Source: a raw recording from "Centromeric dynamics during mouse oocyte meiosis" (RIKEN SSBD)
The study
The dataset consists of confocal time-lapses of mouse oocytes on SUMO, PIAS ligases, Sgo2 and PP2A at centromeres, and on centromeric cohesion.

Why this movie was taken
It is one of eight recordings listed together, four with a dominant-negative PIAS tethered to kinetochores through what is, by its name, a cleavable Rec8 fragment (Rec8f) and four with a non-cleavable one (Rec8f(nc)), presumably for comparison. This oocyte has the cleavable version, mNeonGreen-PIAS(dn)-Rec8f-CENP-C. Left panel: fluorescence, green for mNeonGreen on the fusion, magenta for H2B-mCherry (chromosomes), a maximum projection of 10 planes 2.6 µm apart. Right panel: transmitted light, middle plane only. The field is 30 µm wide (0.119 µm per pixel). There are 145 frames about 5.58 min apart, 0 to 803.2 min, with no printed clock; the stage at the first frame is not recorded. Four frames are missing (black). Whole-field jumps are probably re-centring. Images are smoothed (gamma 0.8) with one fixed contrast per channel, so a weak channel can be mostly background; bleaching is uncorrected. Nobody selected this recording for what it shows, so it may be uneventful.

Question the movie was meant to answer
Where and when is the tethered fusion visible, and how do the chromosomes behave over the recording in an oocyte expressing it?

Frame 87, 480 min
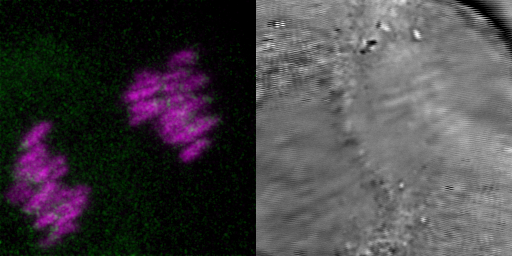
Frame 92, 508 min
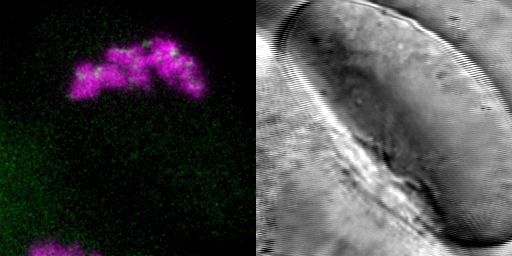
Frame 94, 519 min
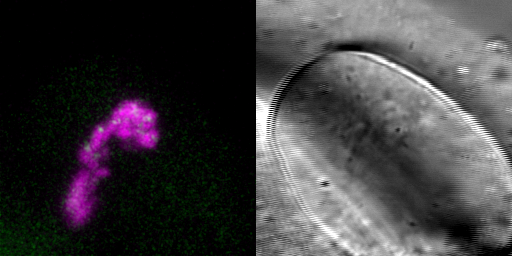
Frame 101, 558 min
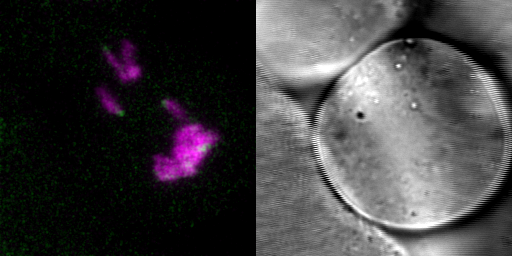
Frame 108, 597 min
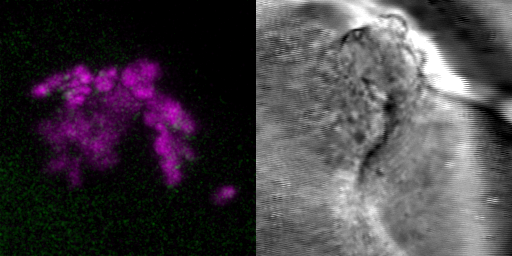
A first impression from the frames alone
The presumed polar body segregates condensed chromosomes unevenly and is cut by a furrow about an hour after anaphase I. Seen: the chromosomes split within about two frames into a compact mass and a fainter arc about 17 µm apart, with about five bodies between them. By 558 min a rounded cell about 23 µm wide touches a second rounded cell. Established: first polar bodies often fragment or degenerate, so a division alone is not surprising. Inference: poleward separation of chromosomes before furrowing looks like a spindle-driven, anaphase-like event without a second arrest, in a cell where CSF or checkpoint control may be weak. Its timing, well before any division of the oocyte, is the notable part.

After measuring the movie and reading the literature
Polar body pinches apart, then apparently rejoins the egg
In one mouse egg of six examined, the small cell thrown off at the first meiotic division pulled its chromosomes into two groups and pinched into two lobes within about 80 minutes, and over roughly the next 100 minutes at least part of it seems to have fused back, its chromosomes gathering with those of the egg.

Not tested, and needed: membrane and tubulin markers, full z-stacks, a chromosome spread, and uninjected oocytes. The event is one cell; none of five companions shows it, and the polar body was followed for a stretch in only two of those.

The first reader saw a polar body split its chromosomes and then be cut in two. The pixels bear out the sequence but show a different ending. Anaphase I occurs between frames 86 and 87, giving two nearly equal sets 18 µm apart. The microscope then follows the extruded cell. At frames 94-97 one oval cell holds a set with about the H2B signal of one anaphase half, so the second group was not the oocyte's. At frame 98 the set parts, at 99 the groups are 16.5 µm apart with several bodies between, at 100 the outline indents, and at 101 two rounded cells touch, about 67-78 minutes after anaphase I. Movement before indentation, with kinetochore dots at the outer edge of the larger group, favours pulling by microtubules; this is inference. Unevenness is suggested at frame 98 but not established, since the second group then dimmed and left the field, and at frame 106 the two labels have equal signal.

From frame 105 to 109 the boundary between lobe and oocyte fades. Chromosomes string out next to the oocyte's own set, and by 118-119 there is one cluster. Its final area is 0.99 of the metaphase I area, against 0.67-0.84 in five companions. Against this, total H2B dips from 8.0 to 5.2 in between, some bodies reach the field edge, final H2B is no higher relative to metaphase than in L44, and the body count overlaps one companion and cannot prove 40 dyads.

Projection could place polar-body chromosomes over the oocyte's, and the single transmitted plane, shifted by re-centring, can hide a boundary. L49 shows the second effect, but its polar-body mass stays compact and apart before leaving; here chromosomes disperse and trail into the cluster. I put return of at least part of the polar body at 0.75.

The best account is an unstable first polar body that was split and pinched and then at least partly taken back. A complete anaphase-II-like division with weak CSF is less well supported. No link to the tethered fusion can be made from one cell.

The record holds no paper text, the source paper was not found, and the nearest paper opened, PMC4074394, concerns large polar bodies only and was checked by search terms. Division and retraction of polar bodies are known in general, so this is a single instructive case and mainly a correction.

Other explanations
1. True precocious anaphase II in the polar body with complete cytokinesis (first reader's reading): split before furrow fits; the two-lobed state did not persist in view and chromatids were not resolved. About 0.2 for sister separation.
2. Whole dyads scattered by a disorganised spindle or by cortical contraction, without cohesin cleavage: fits the scattered bodies and later regathering; contraction alone does not explain the outer-edge kinetochores. About 0.45 as cause of the split.
3. Fragmentation of a dying polar body: chromosomes stay condensed with kinetochore dots and later approach the oocyte's cluster. About 0.1.
4. Boundary loss is only a focus or re-centring effect and the polar-body chromosomes left the imaged volume: L49 frames 96-105 shows this can happen, but there the mass stays compact and apart before leaving; here chromosomes disperse and trail into the cluster. The H2B dip and bodies at the field edge keep this open. About 0.25.
5. The second set belongs to the oocyte: against, one outline holds both parts at frames 94-98 and the total is about one anaphase half; from frame 106 the oocyte's dim set is separately visible. Under 0.05.
6. Phototoxicity, injection or overexpression as ultimate cause: not excluded, no uninjected control.

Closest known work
Nearest opened: PMC4074394 (opened with search terms only; no match for reabsorption, refusion, retraction, division or 2-cell terms; abstract opening). DMSO gives large polar bodies and 2-cell-like MII oocytes. Same: abnormal first polar bodies. Different: nothing found there on a polar body splitting and rejoining.
Not opened, abstract opening only: PMC3849472, porcine first-polar-body chromosomes transferred into enucleated MII oocytes can complete the second division; same competence, but artificial transfer. PMC10654508, meiotic midbody cap in mouse oocytes; relevant to sealing. PMC3878103, PMC6065292, PMC11095938, polar-body extrusion failure or large polar bodies after loss of function; here extrusion occurred and then appears to have reversed.
From general knowledge, not retrieved: first polar bodies can divide, fragment or be retracted. What is left as new is only the sequence, split then furrow then apparent return, in one cell.

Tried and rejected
Integrated H2B as a ploidy measure: rejected, it rises late in all cells and dips with position. Peak counting: gives 34-42 for 20 bivalents, and one companion window equals this cell, so not a chromosome count. Smoothed green as boundary marker: ambiguous late. Intensity ratio of the two masses as proof of uneven segregation: rejected. Searches on polar-body division, resorption, bridge, CSF failure and fragmentation gave no direct match.

